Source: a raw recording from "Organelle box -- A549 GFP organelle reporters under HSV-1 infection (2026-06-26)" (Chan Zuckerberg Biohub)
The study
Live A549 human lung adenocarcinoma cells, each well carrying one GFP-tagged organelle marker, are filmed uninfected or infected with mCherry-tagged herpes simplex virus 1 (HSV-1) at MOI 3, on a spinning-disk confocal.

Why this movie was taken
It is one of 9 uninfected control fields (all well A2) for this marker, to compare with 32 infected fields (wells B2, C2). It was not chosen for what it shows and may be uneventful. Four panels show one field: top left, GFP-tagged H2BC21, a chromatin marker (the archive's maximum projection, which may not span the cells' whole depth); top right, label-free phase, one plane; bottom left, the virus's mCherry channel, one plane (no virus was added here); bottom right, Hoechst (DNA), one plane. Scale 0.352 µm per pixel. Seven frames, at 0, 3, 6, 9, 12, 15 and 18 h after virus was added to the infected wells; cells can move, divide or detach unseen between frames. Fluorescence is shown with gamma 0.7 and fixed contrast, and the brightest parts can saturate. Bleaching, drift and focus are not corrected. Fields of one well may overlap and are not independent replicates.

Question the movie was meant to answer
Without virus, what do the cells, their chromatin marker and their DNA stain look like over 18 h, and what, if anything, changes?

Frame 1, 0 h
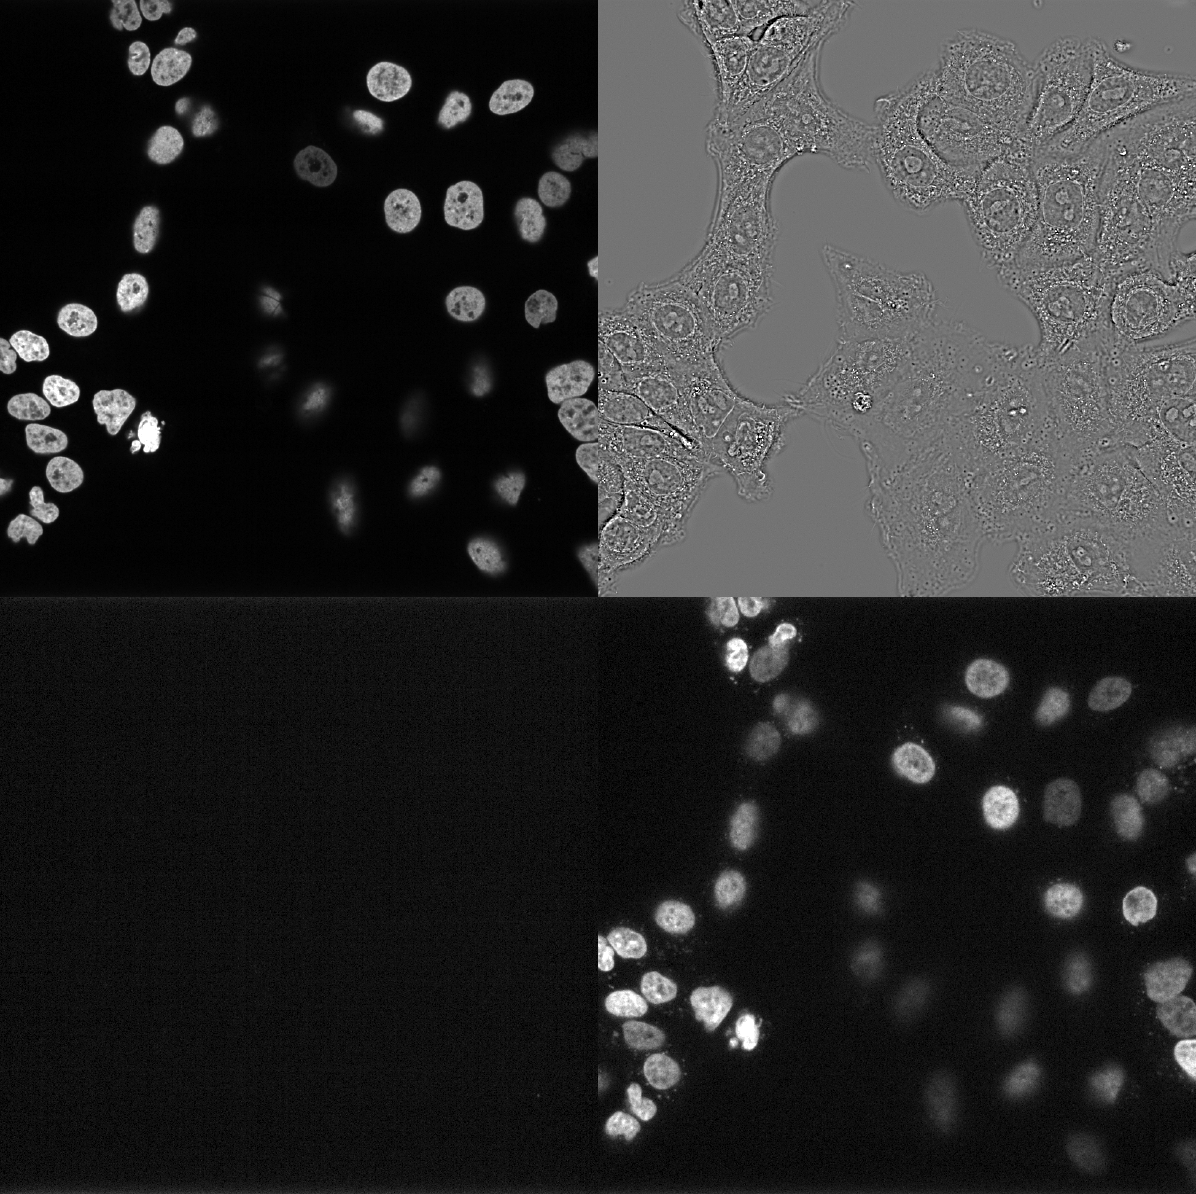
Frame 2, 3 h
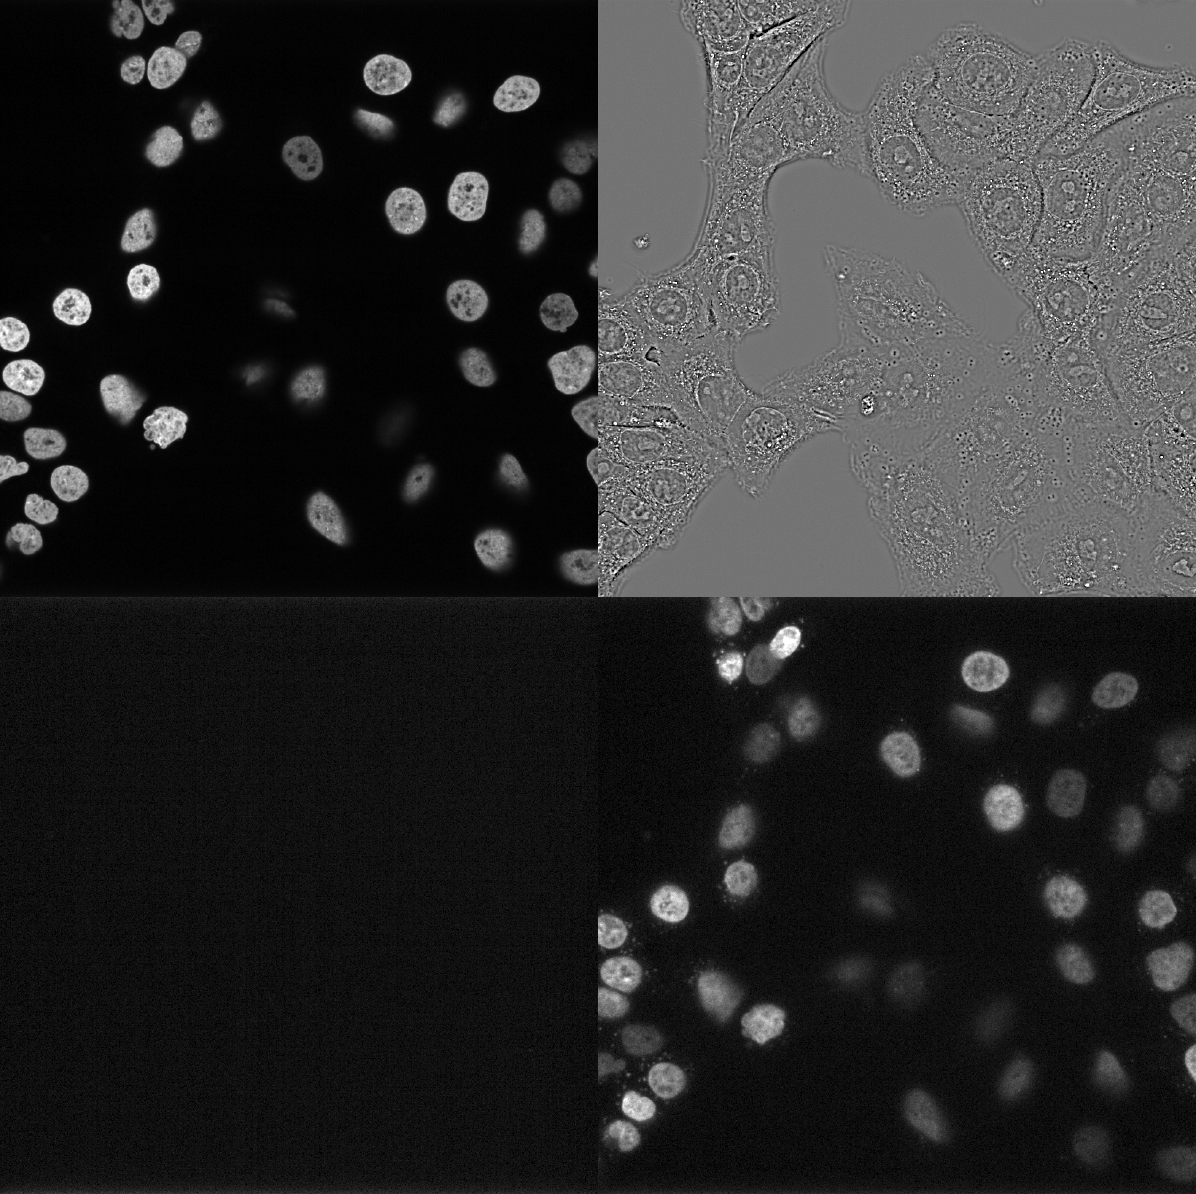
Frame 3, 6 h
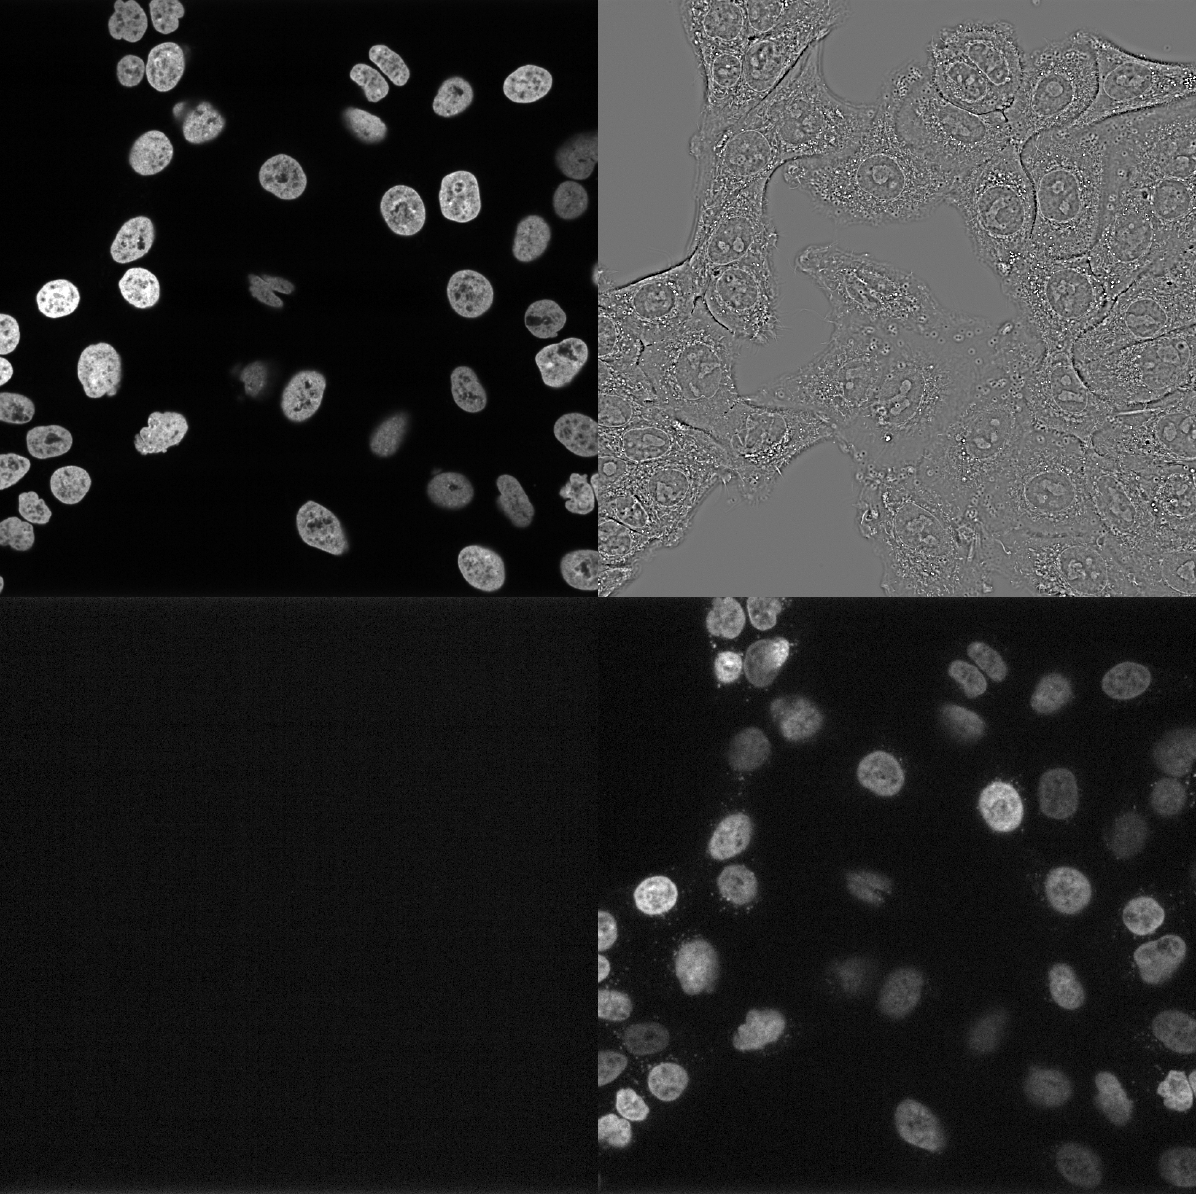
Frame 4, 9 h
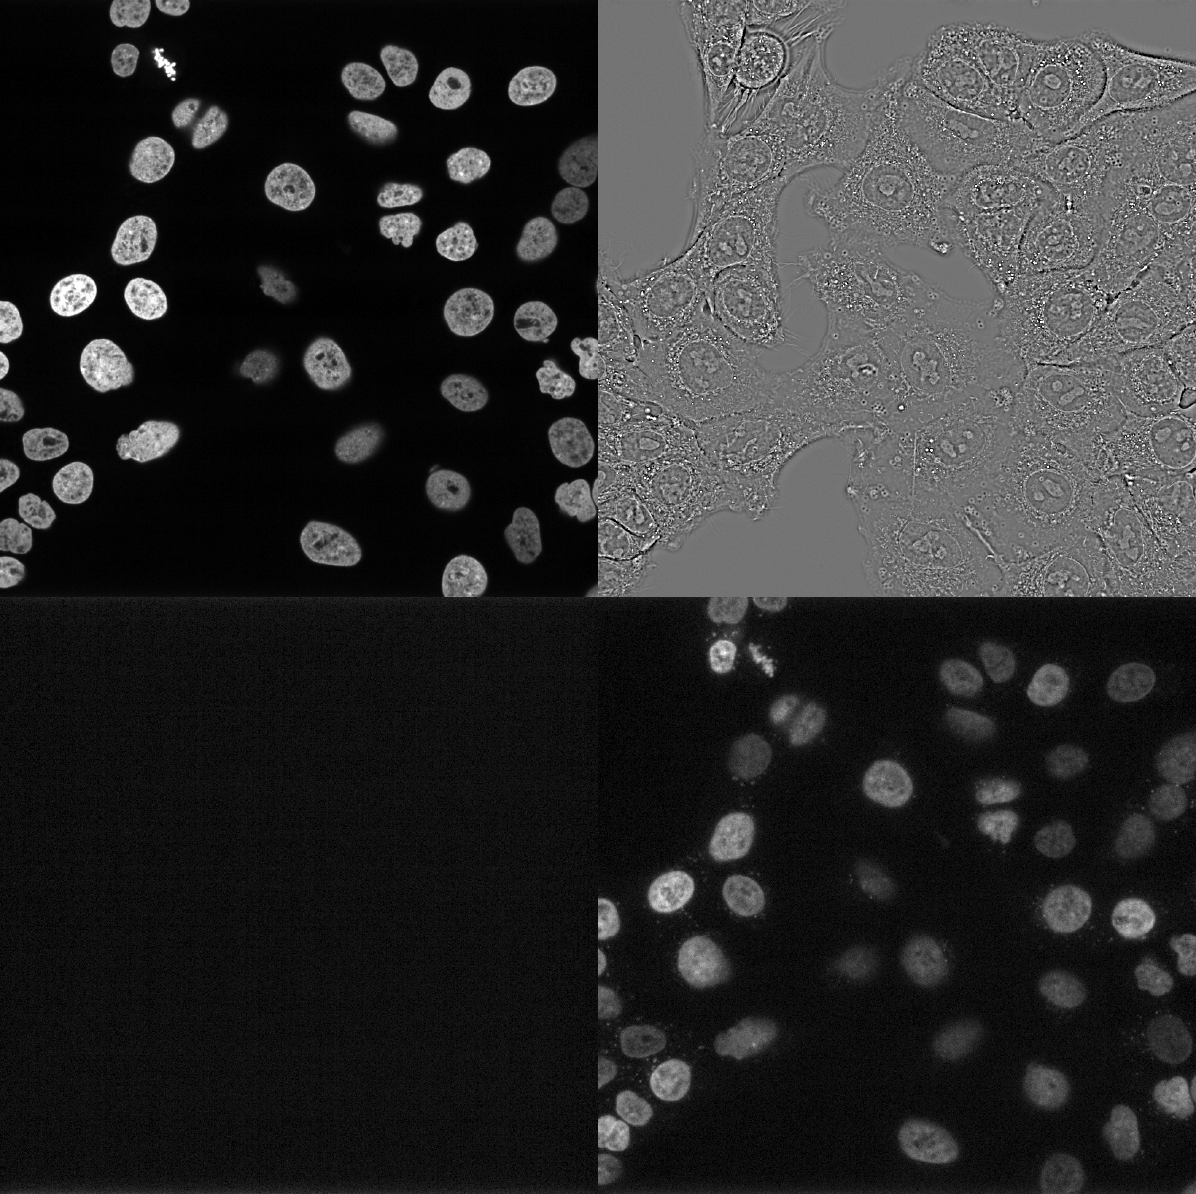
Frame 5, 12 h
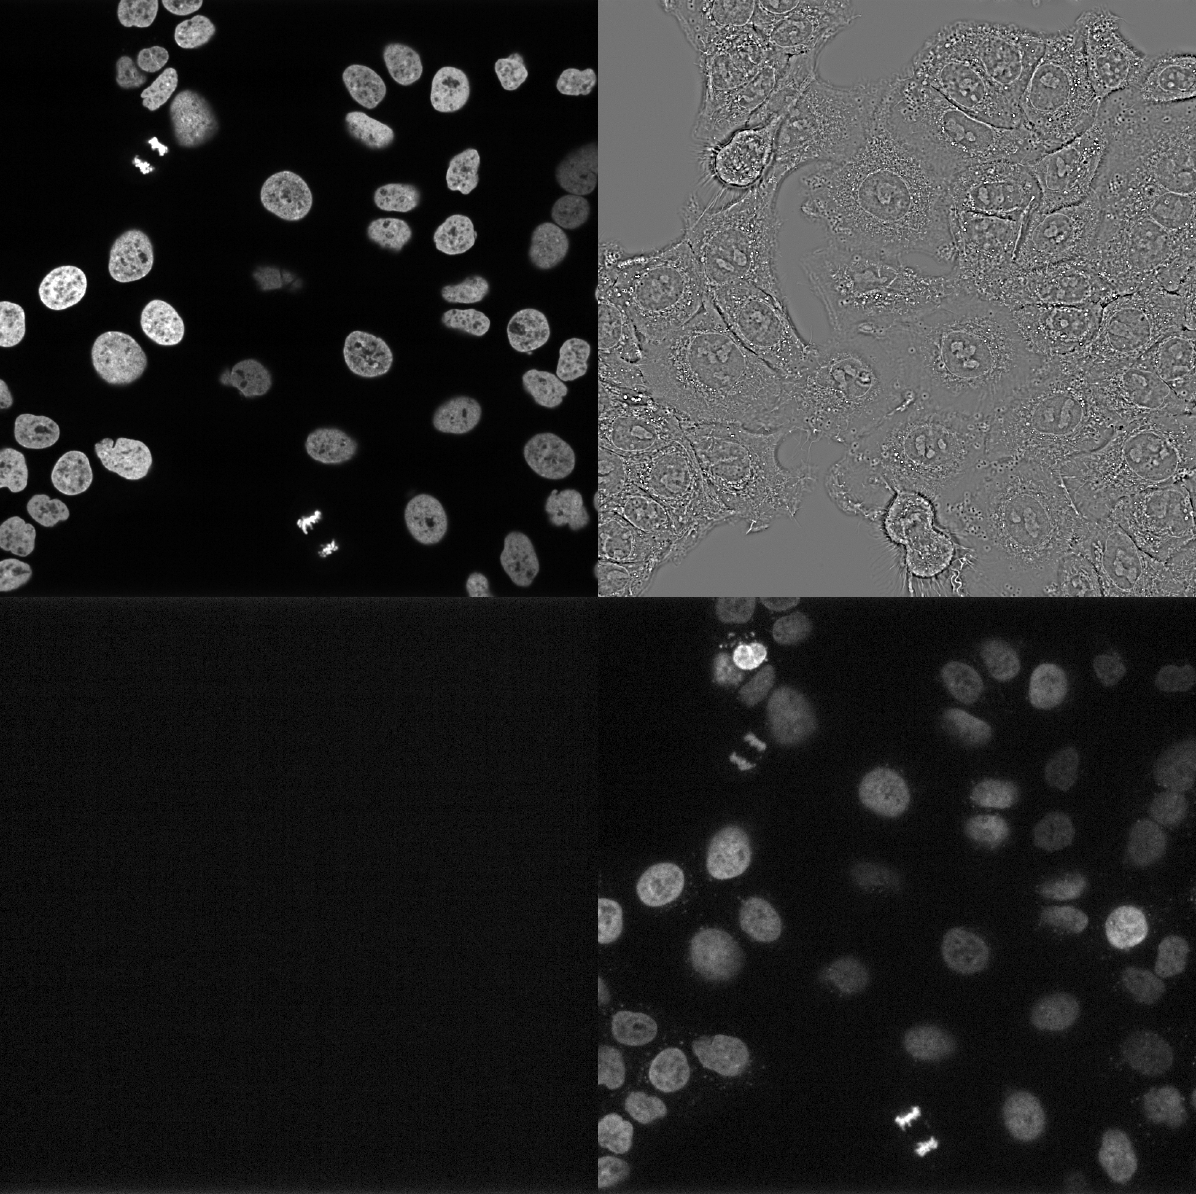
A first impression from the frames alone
A cell that probably failed to segregate its chromosomes re-enters mitosis within about 15-18 h. The frames show clumped chromatin with satellites at 0 h, one heavily lobed nucleus from 3 to 15 h, and a separating chromatin pair in two small blebbing cells at 18 h. Failed division often triggers p53/p21 arrest, and A549 cells are generally regarded as p53 wild-type, so cycling on with a grossly deformed nucleus is notable. One caution is that the two masses look small for the progeny of a large, possibly doubled genome, so much chromatin may lie outside the projection or the identity may be wrong. The exit from the first mitosis and the entry to the second fall in 3 h gaps.

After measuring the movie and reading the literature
Lobed nucleus probably divides; failed first division unproven
One uninfected lung cancer cell begins the film with clumped chromatin, forms a single lobed nucleus that lasts from 3 to 15 hours, and probably divides at the same spot by 18 hours, but whether its first division failed or its DNA was doubled was not seen and cannot be tested in this film.

The tests this claim most needs could not be run: DNA content of the lobed nucleus, the first mitosis itself, and the 15-18 h gap. One test that could be run went against the reading: the final pair carries far less GFP than expected.

In one cell on the lower edge of the left island, chromatin at 0 h is condensed and saturated with satellites, while the cell is flat in phase. That suggests a cell leaving mitosis, by inference. From 3 to 15 h a single lobed nucleus can be followed, growing from 1496 to 2109 px. At 18 h a furrowed, blebbing pair with two condensed masses lies 4 px from its last place.

Is the pair that cell's progeny? I measured 15 other mother-to-mitotic links. Mitotic H2B was 0.27-0.56 of the mother's, with one at 1.03; here it is 0.14, outside them all. Hoechst, at 0.79, is ordinary. Masses partly outside the GFP projection would produce this; so could a different, dimmer mother. Distance is weaker evidence than I first reported: dividing cells moved up to 51 px, one uncertain link 101, and the plate cell to the left is 92 px away. Yet two new, dimmer nuclei remain where that plate cell was, no other neighbour is missing, and the lobed nucleus is gone. The touching nuclei could not be split to check the balance. I put identity at about 80%.

That the first mitosis failed is untested. No obvious sister and a large early nucleus favour it. But the nucleus never exceeds the sizes of other nuclei linked to mitosis here (1379-2442 px), and the pair's Hoechst (366) matches a normal anaphase (362). A daughter with lagging chromosomes that divides again fits as well. p53 response is not visible in this film.

Could the imaging have made it? The lobed nucleus is seen in two fluorescence channels and phase, so no. The small look of the 18 h masses, however, is probably a projection effect. Frames 3 h apart hide both divisions.

In 2 of 3 other control fields a comparable start was found, one clear and one weak; neither cell divided by 18 h. Division therefore followed in 1 of 3, all in one well.

Cycling on is not surprising: fibroblasts need not arrest after cleavage failure (PMC554097), and A549 are reported to double in 19 h (PMC6039982). The nearest paper, PMC13672370, describes deformed nuclei after induced slippage in RPE-1. What is left as new is one unproven, untreated A549 example.

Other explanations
1) One daughter of an ordinary or error-prone division with lagging chromosomes, sister unseen, dividing again normally (about 40%). For: nuclear size and pair Hoechst in the normal range. Against: no obvious sister; large early nucleus. 2) Mistaken identity, the pair being the plate cell's or an incoming cell's (about 20%). For: pair H2B 134 is half the plate's 270 and far too low for the lobed nucleus; displacement does not exclude it. Against: Hoechst would have to rise from 158 to 366 (though it is a single plane), a plate at 15 h would still be in anaphase-telophase at 18 h, and the lobed nucleus would have to vanish or swap places. 3) Aborted mitotic entry and return to G2 (about 10%). H2B rises 1.28-fold from 3 to 15 h, but a dividing neighbour rises 1.29-fold (476 to 616), so this does not discriminate. 4) Death at 0 h: rejected, the nucleus decondenses and grows. 5) Stress from handling or Hoechst before filming: not testable. Rivals overlap with the main reading and do not sum to 100%.

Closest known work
Nearest: PMC13672370 (opened, passages): induced mitotic slippage in RPE-1 gives a single deformed, low-solidity nucleus, still deformed in the next G2; p53-depleted cells used for several cycles. Same: condensed exit to a lobed nucleus in live H2B imaging. Differs: drug or CCNB1 depletion, ploidy established, other cells, many cells. PMC554097 (opened, first 12,000 characters): says tetraploidy, extra centrosomes or cleavage failure do not themselves arrest primary human fibroblasts. PMC3208627 (opened, passages): tetraploid HCT116 and MEFs can divide bipolarly. PMC6039982 (opened, passages): control A549 doubling time 19 h. PMC10858565 (opened, passages): abnormal A549 divisions, mostly under drugs. PMC11287020 (opened): no A549 hit. PMC7502055, PMC2851613 (abstracts only): fates of micronucleated HeLa. Left as new: only one apparently spontaneous, untreated A549 example with ploidy unknown.

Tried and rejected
Ploidy from summed signals: not usable (GFP projection, saturation, gamma; Hoechst one plane and fading). Displacement of all matched nuclei (maximum 45.6 px) as proof of identity: withdrawn, because matching favours short moves and dividing cells moved up to 51 px, one uncertain link 101 px. My earlier comparison with one neighbour's H2B ratio: replaced by 15 other links. My earlier pre-mitotic size range of 1954-2509 px: replaced by 1379-2442 px. Splitting the merged nucleus at 18 h: failed. Daughter tracking in A_2_3: merged nuclei, discarded. Lobed nucleus as (128,386) at 18 h: judged unlikely, H2B 478 against 987.

